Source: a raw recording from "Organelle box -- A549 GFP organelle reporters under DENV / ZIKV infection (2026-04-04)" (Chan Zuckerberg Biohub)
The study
Live human A549 lung adenocarcinoma cells, each well carrying one GFP-tagged organelle marker, were imaged in 3D on a spinning-disk confocal under three conditions, one well each for this marker: uninfected, Dengue virus and Zika virus.

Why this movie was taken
It is one of nine fields of the uninfected control, well D1, for comparison with infected wells D2 (Dengue) and D3 (Zika). It was not chosen for what it shows and may be uneventful. Left panel: GFP-tagged EDC4, a P-body marker, as a maximum projection that may not span the cells' whole depth; gamma 0.7, fixed contrast, brightest parts can saturate. Right panel: label-free phase of the same field, one plane, reconstructed from brightfield. The machine-predicted nucleus and membrane channels are not shown. Five frames, at 0, 6, 12, 18 and 24 h after the first frame; cells can move, divide or detach unseen between frames. 0.352 µm per pixel. No virus was added to this well. Bleaching, drift and focus are uncorrected, so changes in brightness or sharpness may be technical. Fields of one well may overlap and are not independent replicates.

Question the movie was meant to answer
How do EDC4-GFP signal, its distribution, and the cells' shape and number look over 24 h without infection, as a baseline for the infected wells?

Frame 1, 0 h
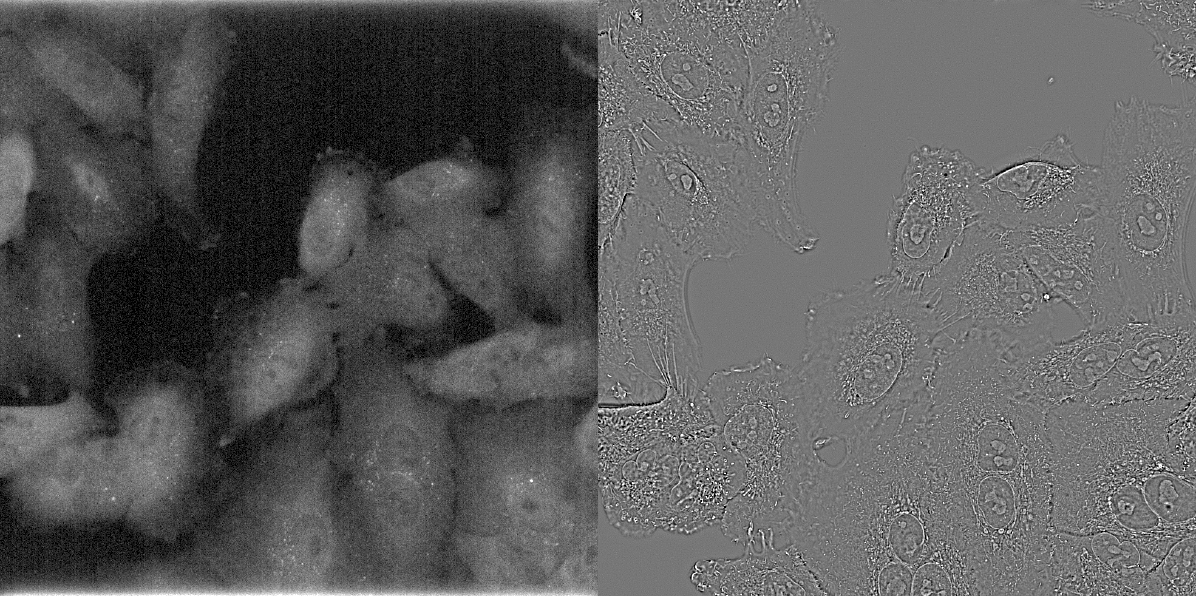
EDC4 is a scaffold of the mRNA decapping machinery: in human cells it links the decapping enzyme DCP2 to its activator DCP1A and helps both gather in P-bodies, cytoplasmic condensates of repressed mRNA and decay factors. P-bodies exchange proteins with a dilute cytosolic pool, so their number and size depend on how much untranslated mRNA is available and on cell state. Flaviviruses have been reported to disturb P-bodies and recruit some of their components; this virus-free well shows how much the pattern varies without infection.

At the start, the A549 cells form a subconfluent, well-spread epithelial sheet. Cells at its open edges extend thin lamellae and retraction fibres, nuclei are intact with prominent nucleoli, and no cell is clearly rounded for mitosis or death. Most EDC4-GFP signal is a diffuse haze, varying between cells and overlying the nuclei too, where small dark spots probably mark nucleoli. The haze may include autofluorescence and differences in cell thickness. Only sparse, faint puncta stand out, many clustered beside nuclei. Some are probably P-bodies, but the clustering in granule-rich cytoplasm would also fit autofluorescent lysosomes, so with a signal this weak not every dot can be counted as one.

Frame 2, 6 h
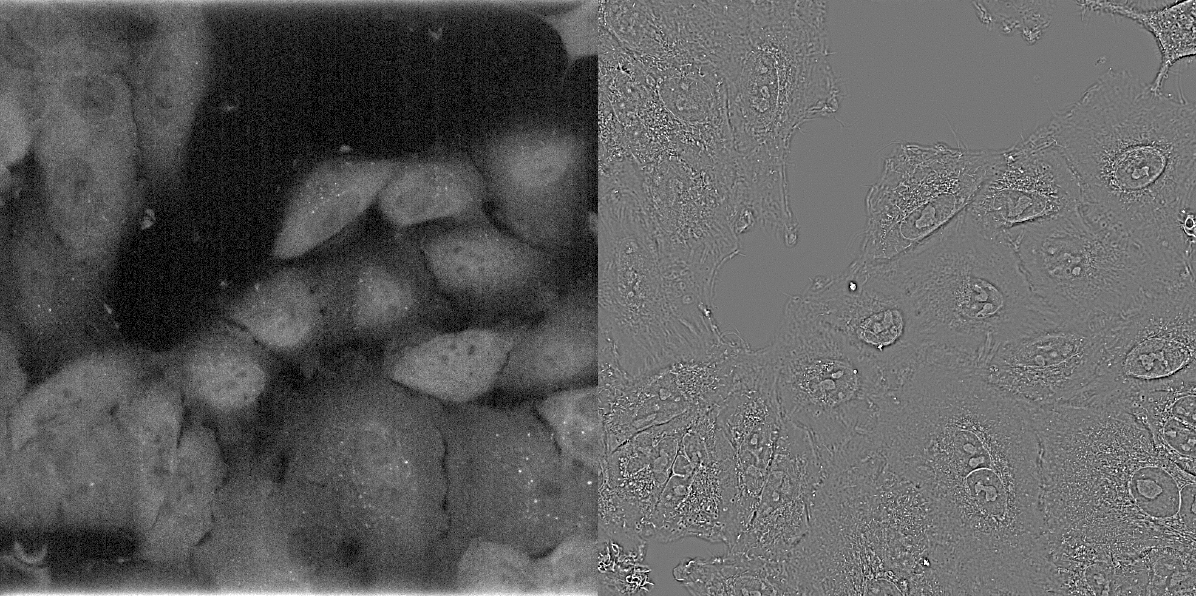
The uninfected sheet is remodelling through ordinary epithelial motility. Cells on the left and in the central group have spread toward each other, so cell-free space falls from about 18% to 12% of the field: the narrow arm between them shrinks, the opening at lower left nearly closes, and the larger opening above persists. Edge cells still extend lamellae, and one at the upper-right border is now angular and dense with thin processes, probably a retracting or migrating cell. The central group has rearranged but holds about the same number of nuclei (seven, now eight), so spreading explains most of the cover. Any extra nucleus could come from a division or an arrival, since no mitosis is visible and six hours separate the frames.

EDC4-GFP remains mostly diffuse, with no general shift into puncta. Several central cells look compact in this channel, but phase shows broad, flat cytoplasm around them; their strongest signal lies over the nucleus and the thick cytoplasm beside it. Dark spots within the haze over several nuclei now match phase-visible nucleoli, strengthening the earlier reading and suggesting that some of the signal is nucleoplasmic, whether tagged protein or autofluorescence. Puncta stay uneven: two large, flat lower cells carry scattered perinuclear dots, while the lower-left cluster shows almost none. That cell-to-cell spread is therefore part of the virus-free baseline.

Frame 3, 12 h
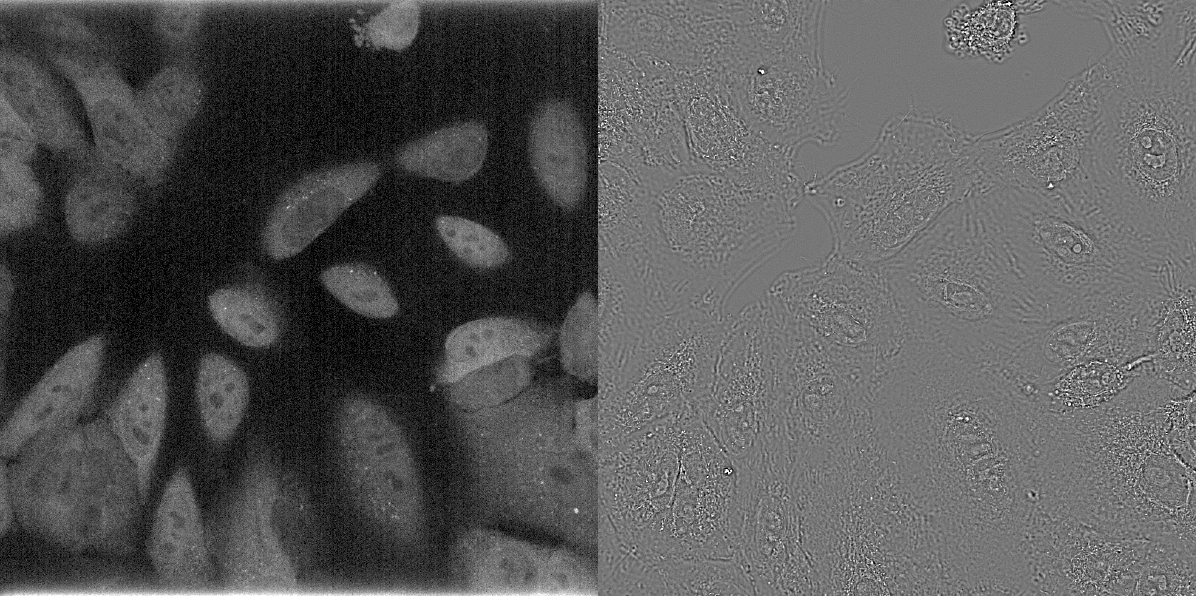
The uninfected sheet keeps migrating and has halved its remaining opening to about 6% of the field: a central cell and the left-hand cells have spread until their edges meet or almost meet across it. In the gap's upper part sits a compact, granular cell with bleb-like fragments beside it, probably dying or detaching, though its earlier history is unseen. On the right, another dense cell with thin processes presses against a brighter neighbour.

The cells have not shrunk, although across the centre EDC4-GFP now appears confined to small ovals. Phase still shows broad, contiguous cytoplasm around them, and cells at upper left, lower left and lower right keep cytoplasmic signal. The projection therefore probably sits higher than before, missing thin lamellae and sampling mainly nuclei and thick perinuclear cytoplasm where cells are flat. The sharp, nucleolus-shaped gaps strengthen the case for nucleoplasmic signal in many cells. One elongated cell instead has a nucleus, outlined in phase, that is dimmer than its punctate cytoplasm, so the nuclear-to-cytoplasmic balance varies without virus. Puncta remain sparse and mostly perinuclear; any apparent loss from flat cells cannot be read as P-body disassembly.

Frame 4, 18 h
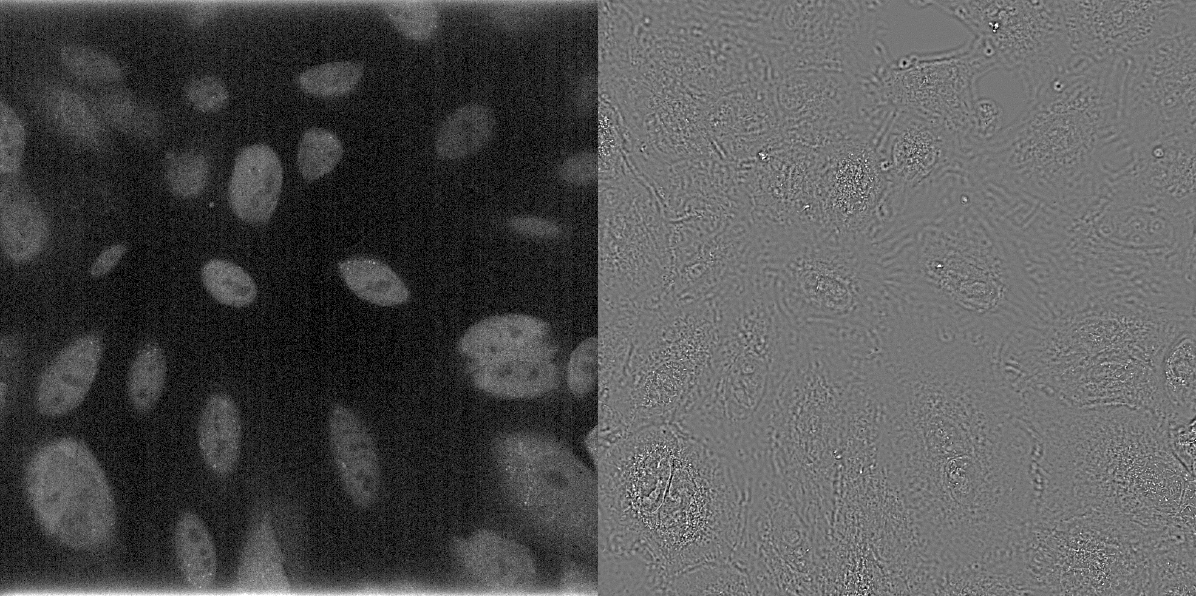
The uninfected sheet has spread almost to confluence: cells on both sides now cover most of the opening, leaving small cell-free pockets near the top, about 1% of the field. The blebbing cell is no longer recognisable in the gap. A granular cell now lies at its edge, but whether the first one respread or detached went unseen, so its death remains unproven. The dense cell on the right is also no longer distinct. Where it pressed against its brighter neighbour there is now a double oval, each half with its own nucleolar gaps, so the dense cell has probably respread beside that neighbour; one lobed nucleus is less likely.

EDC4-GFP is even more restricted to nucleus-sized ovals with nucleolar gaps. Cells that kept tapered cytoplasmic signal at lower left now show mainly ovals. Phase has also lost fine detail, whereas other fields of this well keep filled cytoplasm and sharp phase at this time, so a focal shift in this field explains the loss better than bleaching or nuclear import. Puncta look fewer, yet one large lower-right cell keeps scattered dots in its cytoplasm. The dark oval in that cell fits the large nucleolus seen in phase earlier; the nucleoplasm around it is about as bright as the cytoplasm. Cell-to-cell heterogeneity persists, and P-body loss cannot be inferred.

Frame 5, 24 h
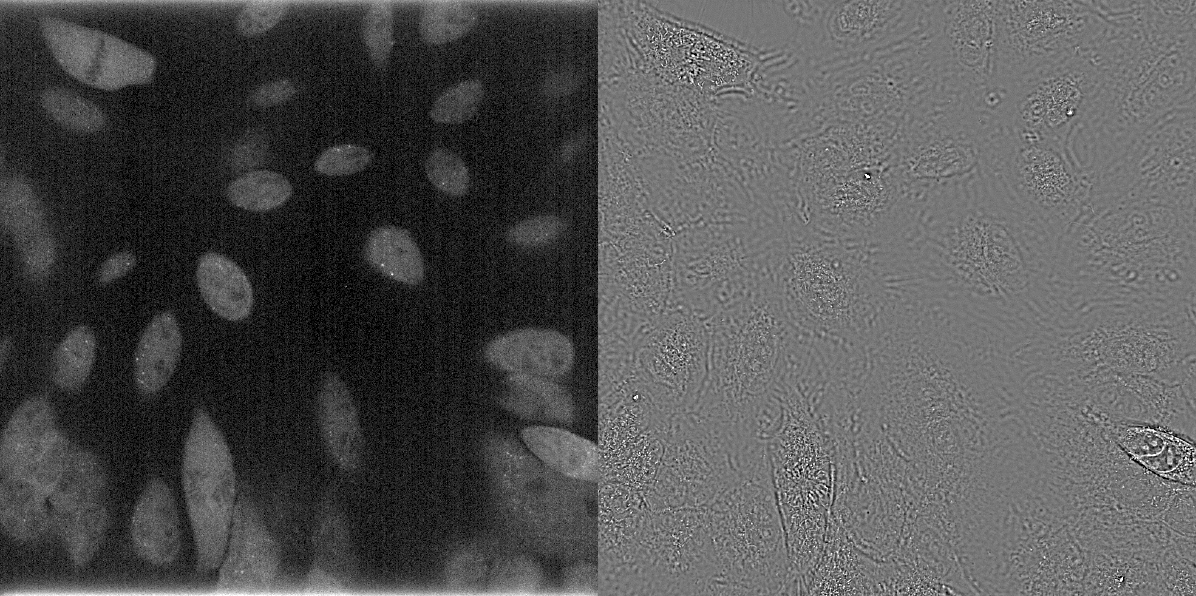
The uninfected sheet is still active at 24 h: the pockets near the top have closed, while individual cells have become compact and spindle-shaped within or against it. One at upper left, beside what may be a small new opening, is probably in metaphase. Diffuse EDC4-GFP fills its body except for a dark transverse band about 3.5 µm wide and 16 µm long, as expected if a metaphase plate excludes the protein after nuclear envelope breakdown. No nucleus or nucleolus is evident on either side of the band, and other fields of this well show similar bands in rounded or polygonal mitotic cells. A cleft between two cells is less likely but not excluded, and no division was seen.

Compact cells at lower centre and right carry signal into their tapered ends, while flat neighbours show mainly nuclear ovals; the compact cell on the right is also sharp in phase where flat ones are blurred. This supports cell thickness and a raised focal plane, rather than nuclear import, as the major influence on the pattern. The double signal on the right has separated into two ovals, as expected for two neighbouring cells.

A central cell has two sharper dots at its nuclear edge, plausible P-bodies, but there is no field-wide increase. The virus-free baseline in this field is therefore mostly diffuse signal, sparse puncta and strong variation between cells.

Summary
EDC4 is a decapping scaffold that moves between a dilute pool and P-bodies, so its pattern reports both condensation and where the unassembled protein sits. In these virus-free A549 cells, diffuse signal dominates throughout, with sparse, faint, mostly perinuclear puncta. At 0 h the cells form a subconfluent, spread sheet with open edges. Neighbours then spread into the opening, so cell-free space falls from about 18% of the field to 12% at 6 h, 6% at 12 h and 1% or less by 18 to 24 h. A granular, blebbing cell at 12 h was probably dying or detaching, and a compact cell at 24 h is probably in metaphase, but neither fate was seen. From 12 h the signal narrows, first in the centre, to mainly nucleus-sized ovals with nucleolar gaps, although phase still shows broad cytoplasm. Phase also loses fine detail and gains fringes, so the optical plane probably rose above the thin cytoplasm. Three other fields of this well keep cytoplasmic signal and sharpen in phase over the same hours, so the narrowing belongs to this field's focus and not to the cells.

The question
The movie answers this partly. The 0 and 6 h frames give the best baseline for distribution: mostly diffuse signal, few puncta and marked variation between cells. No field-wide burst of P-bodies appears at any time. The frames from 12 to 24 h cannot test whether puncta are lost or signal falls, because the apparent retreat from cytoplasm is most likely focal; bleaching alone would not explain it, since the other fields do not fade. Shape is answered better: cells stay largely spread and close the gap, while a few become compact or spindle-like. No mass loss is evident, but migration, overlap and unseen divisions prevent a reliable growth estimate. One field also cannot represent the well: another uninfected field contains a cell with many bright cytoplasmic puncta in every frame, with the strongest two to three times more contrasted than those here.

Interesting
1. Diffuse signal overlies nuclei but spares nucleoli, clearest at 12 to 24 h. Nucleoplasmic EDC4-GFP, free GFP fragments or autofluorescence could explain it. The bright-puncta cell in the other field has less haze than its neighbours and a dark nucleus, so the haze need not track tagged EDC4; much of it may be background. I am confident of the pattern, not its source. Untagged cells, GFP immunoblotting, EDC4 knockdown and antibody staining of fractionated cells would separate these.

2. An elongated cell at 12 h has a nucleus dimmer than its punctate cytoplasm, unlike most neighbours. It may differ in nuclear EDC4, translation state or merely thickness. A large lower-right cell also keeps cytoplasmic dots, but its dark oval is a nucleolus. Confidence is moderate for the contrast and low for mechanism. Full z-stacks with DCP1A and lysosome markers, plus cycloheximide (expected to dissolve P-bodies) and arsenite, would test whether the dots are P-bodies.

3. The compact cell at 24 h has a dark band about 3.5 by 16 µm across its signal, similar to metaphase plates in other uninfected fields. It shows no clear puncta, which fits the reported dispersal of P-bodies around nuclear envelope breakdown in U2OS cells [PMC3534667], though many interphase cells here lack clear puncta too. Confidence is moderate. A DNA dye with imaging every few minutes would identify the band and follow puncta through division.

